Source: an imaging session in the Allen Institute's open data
# A visual neuron that is told the direction of motion and barely passes it on

Near the top of one mouse's primary visual cortex sits a neuron whose dendrites receive an almost perfect account of which way a grating is drifting. The pattern of glutamate arriving on them identifies the direction, out of eight, on 98% of trials. The cell body gives no reliable sign of it. It produces a detectable event about once every ten seconds, more often during gratings than between them, but just as readily on blank trials.

Its firing is nonetheless not random. It comes with brief surges of input spread over many branches, loosely follows the rhythm of the grating, and is strongest when the mouse moves. Two sites on distant branches, perhaps fed by one axon, are often unusually active as it fires. Recorded only at its cell body, this neuron would be set aside as untuned. Its dendrites show what such a cell is hearing.

## The cell and the experiment

A cortical neuron collects thousands of excitatory synapses, each able to release glutamate when its parent axon fires. Their effects combine with inhibition and must cross a threshold before the neuron spikes. In the upper layers this happens rarely.

This neuron carried two sensors. A green one, iGluSnFR4s, reported glutamate arriving at its surface. A red one, RCaMP3, reported the calcium that enters with spikes. The cell body lay at a nominal depth of 83 µm, which suggests the very top of layer 2. It is presumably a pyramidal cell, although no marker confirmed this. A two-beam SLAP2 microscope followed it together with 871 glutamate sites on about 30 stretches of dendrite, 59 to 98 µm deep, all taken to be its own. A site is a small hot spot of release and only approximates a synapse. Signal sizes are given as brightening relative to baseline fluorescence (ΔF/F).

The mouse, a four-month-old male, was head-fixed on a wheel and had no task. For 19 minutes it watched full-screen gratings drifting at two cycles per second, each shown for two seconds with one or two seconds of grey between. Each of eight directions, and a zero-contrast blank, appeared 40 times. Glutamate began to rise about 60 to 80 ms after the screen changed, and did so throughout the session. All measurements below come from this one cell.

## 1. The inputs are selective, but mostly cancel when added

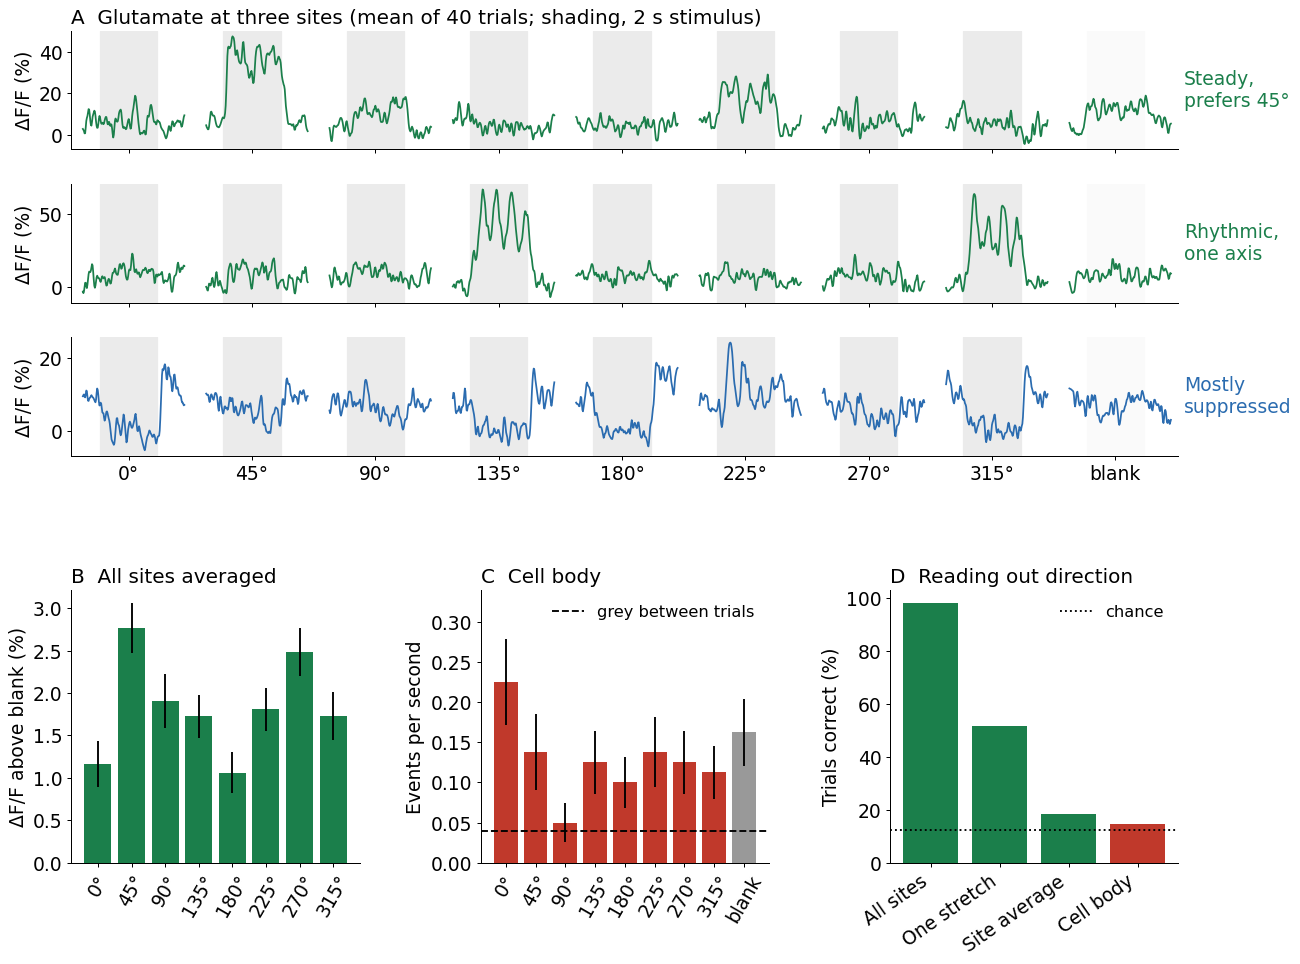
*Three clear example sites (A), the average of all sites (B), the cell body's event rate (C), and how well each signal identifies direction on held-out trials (D). Error bars and bands in all figures are standard errors.*

Of the 871 sites, 682 (78%) responded differently to different directions, and just over half of these also distinguished opposite motions of the same bars. On trials not used to choose their preference, the tuned sites brightened by 7.7% above blank for the preferred direction, by 3.8% for the opposite one, and by less than 1% at right angles. Together the sites identified the direction on 314 of 320 trials, where chance would give 40. A single well-sampled stretch of dendrite typically managed 52%, and a single site 16%. Duplicates do not explain the accuracy: 164 widely spaced sites, excluding those the two beams may both have scanned, still reached 90%.

Every direction had supporters, from 54 to 134 sites each, so adding the sites together removed most of the selectivity. The average varied across directions only 13% as much as individual sites did overall, or a quarter as much as the median site. It identified the direction on 18% of trials, little better than one site alone. A bias survived, however. The average rose by 2.8% for the 45° direction and 2.5% for 270°, against about 1.1% for 0° and 180°. The two favourites lie on neighbouring axes, so the summed input has a broad preference for orientation, centred near 75° (p < 0.001) and present in both halves of the session.

The likely cause is that the cell samples axons with many preferences and favours none strongly. Glutamate imaging does not reveal how much current each synapse delivers, however, so the sum that reaches the cell body could be more biased than this one.

## 2. The cell body has no reliable preference

The cell body produced 111 calcium events, with a median size of 39% and a maximum of 368%. These probably represent spikes and bursts; some lone spikes may have been missed. Only 70 of the 320 gratings drew an event.

Event counts did not differ reliably between directions (p = 0.14 against shuffled trials). The calcium signal identified direction on 15% of trials, against a chance level of 12.5%, but so quiet a cell would score only about 23% even if it fired for one direction alone. With so few events, weak tuning cannot be excluded, and weighting events by size gave a borderline result (p = 0.05 to 0.1). But the hint points the wrong way for simple summation. The most events, 18, came at 0°, one of the two directions with the least glutamate.

The cell fired 0.13 events per second during gratings and 0.04 during the grey between trials, which looks like a visual response. Yet it fired 0.16 per second during blanks, and the pattern held under stricter and looser definitions of an event. Recovery from the preceding grating does not account for it. The first second of 37 blanks contained 11 events, while 32 seconds of ordinary grey at the same delay after a grating contained none.

This oddity was noticed after the fact and could be chance: neither the average glutamate nor any single site clearly told blanks from grey. But the blank may not have been invisible, since the screen's timing marker switched on during blanks too. One guess is that the cell responds to some small change on the screen at least as well as to a full-field grating, which would also recruit strong inhibition from the surrounding cortex.

## 3. Firing comes with a brief, widespread surge

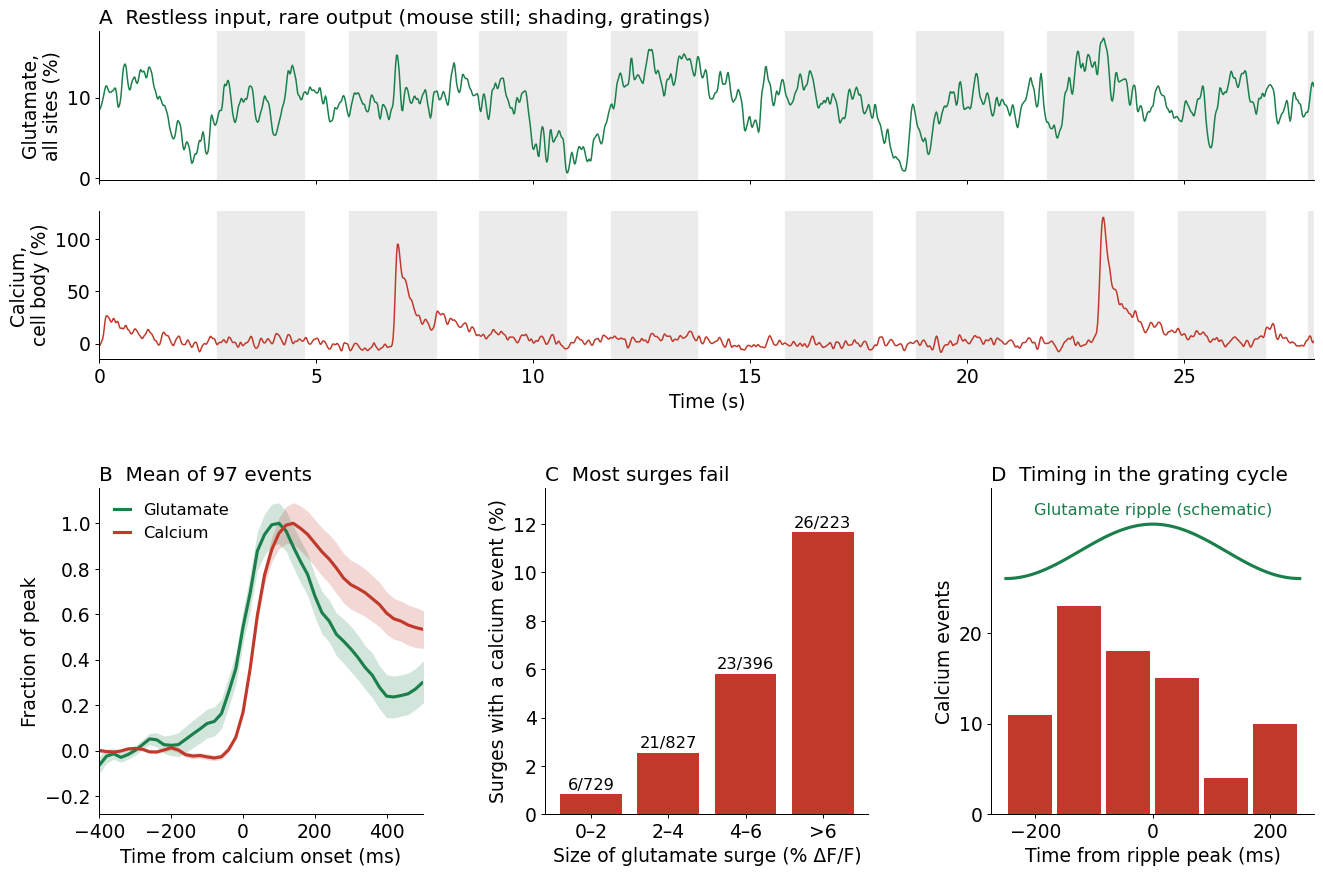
*Average glutamate and cell-body calcium (A), their time courses around firing (B), the chance of firing for surges of different sizes (C), and the timing of events within the grating cycle (D).*

Average glutamate fluctuated constantly, even while the mouse sat still. The fluctuations were not detector noise: with the stimulus response set aside, the two beams, looking mostly at different branches, agreed with a correlation of 0.84.

Glutamate climbed around 87 of the 97 well-separated calcium events, by an average of 3.7% within about 200 ms. Shifting the event times at random never gave more than 1.1%. For comparison, the average grating held glutamate 1.8% above blank, or 2.9% if slow baseline changes are included. The surge was nearly as large, 3.3%, during complete stillness.

It was also broad, and may include glutamate spilling over from synapses on other cells. All 30 stretches and 82% of sites rose on average, although only about a quarter of sites did so reliably on their own. The top tenth supplied about a quarter of the rise on held-out events. But a site's contribution was unrelated to how strongly gratings drove it on average (correlation 0.00).

Glutamate reached half its peak 30 to 40 ms before calcium did. That fits input causing output but does not prove it: the calcium sensor is slower, which could supply the whole lead, and the surge peaked only after firing had begun. Red light leaking into the green measurement could explain at most about 15% of the surge, judging from the cell body, where calcium dominates the signal.

Surges were far from sufficient. The chance of an event rose from under 1% for the smallest to 12% for the largest, so 197 of the 223 largest surges passed without one. The probable missing factors are unrecorded synapses and inhibition. In mouse somatosensory cortex, a single excitatory input to a layer 2/3 pyramidal cell had little effect on its firing, whereas one onto a fast inhibitory neuron could trigger a spike that then inhibited the local network (Jouhanneau and colleagues, 2018, Nature Communications). A surge of local activity may therefore bring its own brake.

## 4. The grating nudges the timing of events

At 602 sites (69%), glutamate rose and fell in step with the passing bars. This is expected of axons that respond to light or dark at a particular place in the visual field. Different sites peaked at different moments in the cycle, and their average kept a ripple only 17% as large as that of individual sites overall, roughly 0.6% in amplitude.

The cell body tended to follow this small remainder. Of the 81 events during gratings, 52 began on the rising half of the ripple, and they clustered about 85 ms before its peak (p = 0.003, or 0.02 when each direction counts only once). The ripple was measured on trials without a calcium event, so the cell's own firing is unlikely to have created it.

A sensor that takes 150 ms to fade lags a rhythm of this speed by about 85 ms. The events therefore gathered near the moment when release itself should peak. The locking was loose, with a strength of 0.30 on a scale from zero to one. Still, it indicates that visual input reaches this cell's output, probably by making threshold a little easier to cross once in every cycle.

## 5. Movement adds input and accompanies the largest bursts

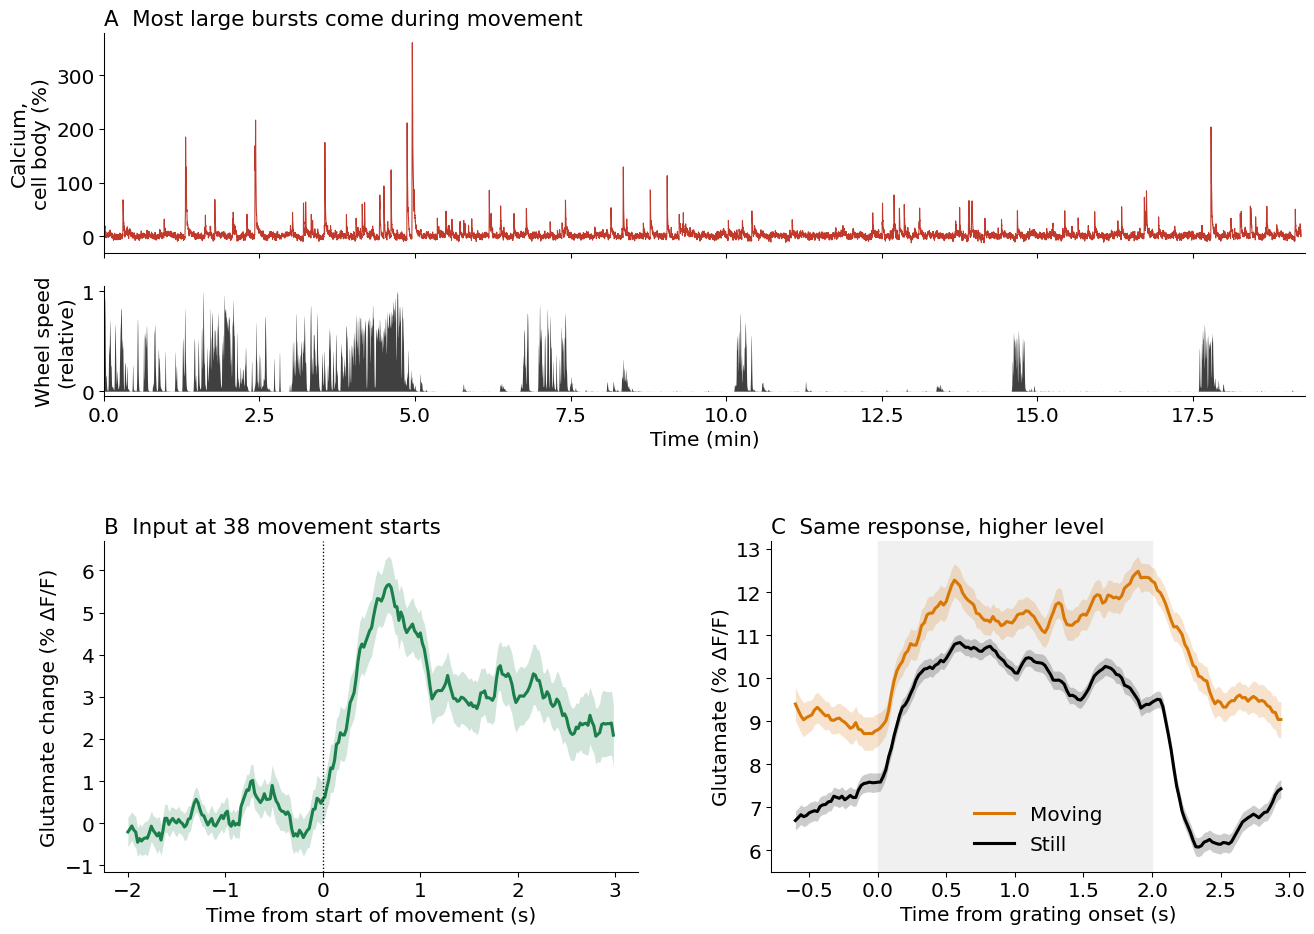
*The whole session (A), average glutamate when movement starts (B), and grating responses while moving and still (C).*

The mouse moved for 29% of the session, mostly in the first five minutes. When it started to move, average glutamate rose by 4.7% over the following 0.3 to 0.9 seconds, about as much as at the onset of the most effective grating. The rise occurred at 35 of 38 starts. It was reliable at 241 sites, while only 11 fell. At least three-quarters of it remained after allowing for measured image motion, although blood flow and unmeasured shifts in depth could contribute.

Movement raised the level of input without enlarging the visual response. Gratings added 2.6 ± 0.4% to the preceding level when the mouse moved and 2.8 ± 0.2% when it was still. Running is known to enlarge the visual responses of pyramidal cells in this area, and to recruit several kinds of inhibitory neuron as well (Pakan and colleagues, 2016, eLife). These inputs showed no such amplification on average, even during unbroken running, when gratings added 1.9 ± 0.5%.

The cell fired 0.14 events per second during movement and 0.08 otherwise. Nine of its ten largest events, those that more than doubled its brightness, came during movement (p = 0.001). The difference in rate persisted after the first five minutes (0.15 against 0.08), although on only 18 events during movement. Movement and arousal cannot be separated here.

The start of movement was itself a poor trigger. The first second after all 38 starts held only three events, about the cell's usual rate, despite a rise in glutamate larger than the average firing surge. That is in keeping with other surges of this size, of which only about 6% came with an event. A general rise in glutamate, whatever its source, was seldom enough.

## 6. Some inputs withdraw, and few ignore the gratings

Averaged over directions, gratings raised glutamate above blank at 335 sites (38%) and lowered it at 49 (6%). The suppressed sites lay on 15 stretches, and their typical fall, 4.7%, matched the typical rise at driven sites, 4.5%. Sites picked as suppressed in half the trials all fell in the other half. Withdrawal was quick, reaching half its depth in 100 ms, compared with 128 ms for the rise at driven sites, and it cancelled about 14% of their contribution.

Because the sensor reports arriving glutamate, this suppression should arise upstream of the recorded neuron. These axons are probably active on grey and inhibited by patterns. Most of the suppressed sites, 38 of 49, were also sensitive to direction, so the withdrawal carries information of its own.

Only 52 sites (6%) showed no visual response of any kind. They were somewhat dimmer than the rest, so weak responses may have been missed, but 43 of them produced clear glutamate transients, and as a group they brightened with movement. Synapses that never released would not have been found at all.

A typical site produced three or four transients per minute that stood well clear of noise, which required a brightening of about 70%. They decayed with a time constant of roughly 75 to 150 ms, no slower than the 153 ms published for the sensor itself (Aggarwal and colleagues, 2025, Nature Methods), which suggests brief episodes of release. A typical driven, tuned site gave one on 25% of presentations of its favourite grating, against 5% of blanks. The other presentations were not simply failures, since they still carried two-thirds of the usual response. With every large transient left out, the sites still identified direction on over 97% of trials. Much of the visual message thus arrives in releases too small to pick out one by one.

## 7. A few distant sites behave as though they share an axon

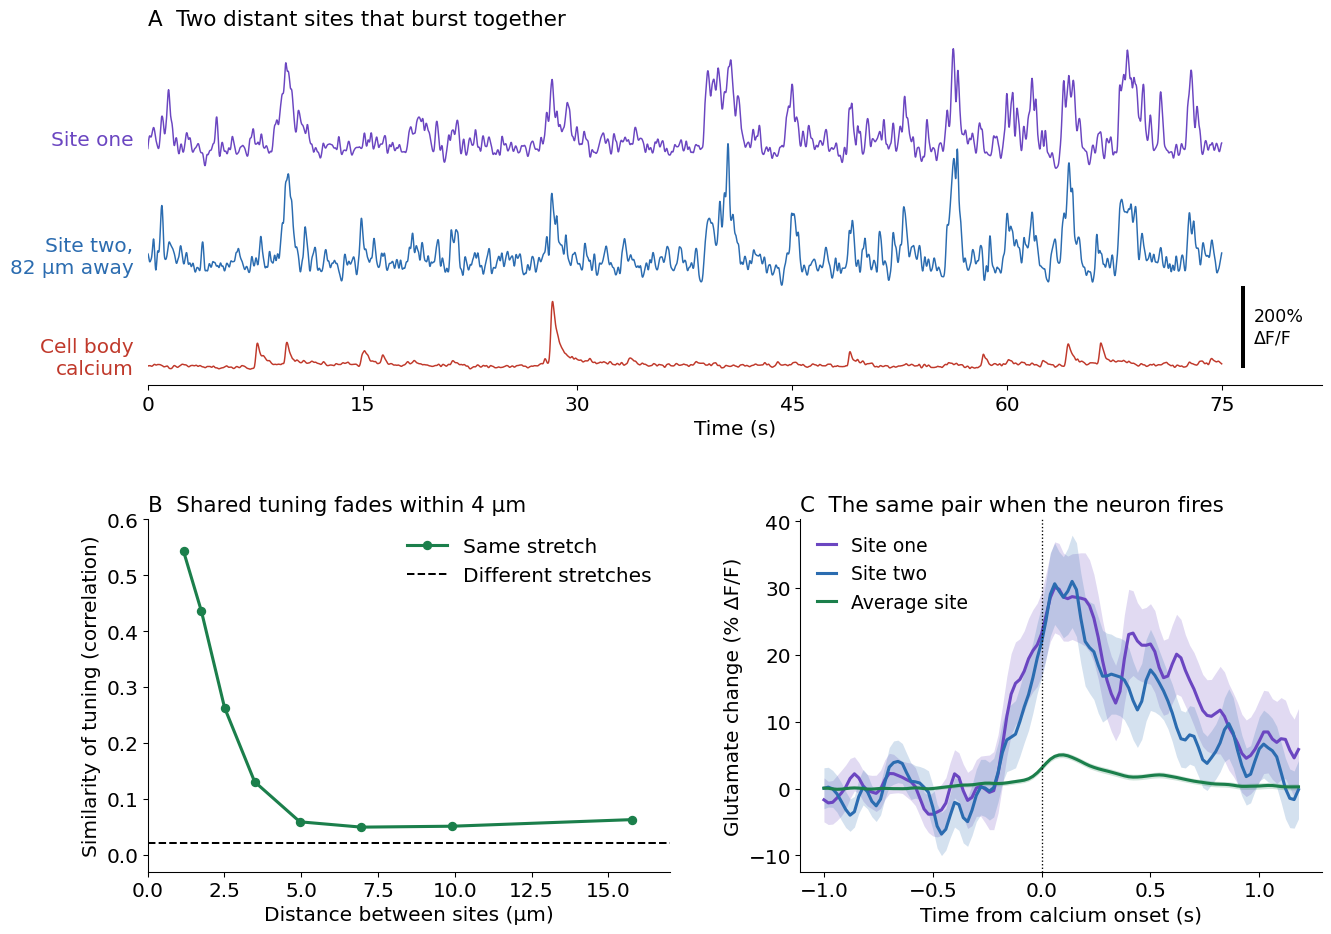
*A coupled pair of sites during a period of frequent bursts (A), similarity of tuning against distance for all tuned sites (B), and the pair's activity around the neuron's own events (C).*

Neighbouring sites had similar tuning, but only over a very short range. Their tuning curves correlated at 0.54 within 1.5 µm, 0.13 at 3 to 4 µm, and about 0.06 out to 20 µm along the same stretch, against 0.02 between stretches. Spreading glutamate, optical blur, and one synapse being counted as several sites could all produce this pattern; the sensor's developers also noted some cross-talk. Branches were at most weakly specialised.

The exceptions were far apart. Among roughly 345,000 pairs of sites on separate stretches, fluctuations were almost entirely independent once the stimulus response and widely shared signals were set aside. Apart from spots scanned by both beams, about fifteen pairs, amounting to eight pairs of locations, correlated at 0.2 to 0.45, whereas time-shuffled recordings never exceeded 0.1. Pairs picked in the first half of the session stayed coupled in the second in 14 of 15 cases. The five location pairs seen by a single beam, whose spacing is certain, were 19 to 95 µm apart.

The simplest explanation is one axon contacting the cell twice, although two tightly synchronised neurons would look the same. Four of the eight pairs also had closely matching tuning. The other four did not, which counts against a shared axon unless its tuning is weak or the sites also pick up neighbouring synapses.

One of those four, 82 µm apart, stood out. When the neuron fired, its two sites rose by 21% and 24%, about six times the average, ranking ninth and sixth among all 871. In surges without firing they rose only 6 to 7%. They led the calcium by roughly 110 ms, though with wide uncertainty (20 to 210 ms). Of their 68 joint transients, 14 fell within 0.2 seconds of a cell-body event, where about three would be expected by chance.

Most of their joint transients thus occurred without the cell firing, so they are unlikely to be echoes of its own spikes. They may belong to an influential partner, or to a cell that merely joins the same bursts of network activity. The pair was singled out after the fact, and its rise at firing was only about half as large during stillness as during movement.

## What this cell suggests

This session shows that a neuron can lack a clear preference for gratings while most of its measured inputs have one. Here the selectivity largely disappears when the inputs are added, and the orientation bias that remains is small beside the fluctuations that the cortex and the animal's movement supply. The output is associated with brief, shared rises in input and with a small set of sites that gratings do not single out.

The neuron may well have a sharp preference for something never shown, such as a small object, another speed or a natural scene. Its deeper dendrites, its synaptic strengths and all of its inhibition went unmeasured. The best guess is that it is a well-connected visual neuron whose effective combination of inputs a full-screen grating seldom assembles.

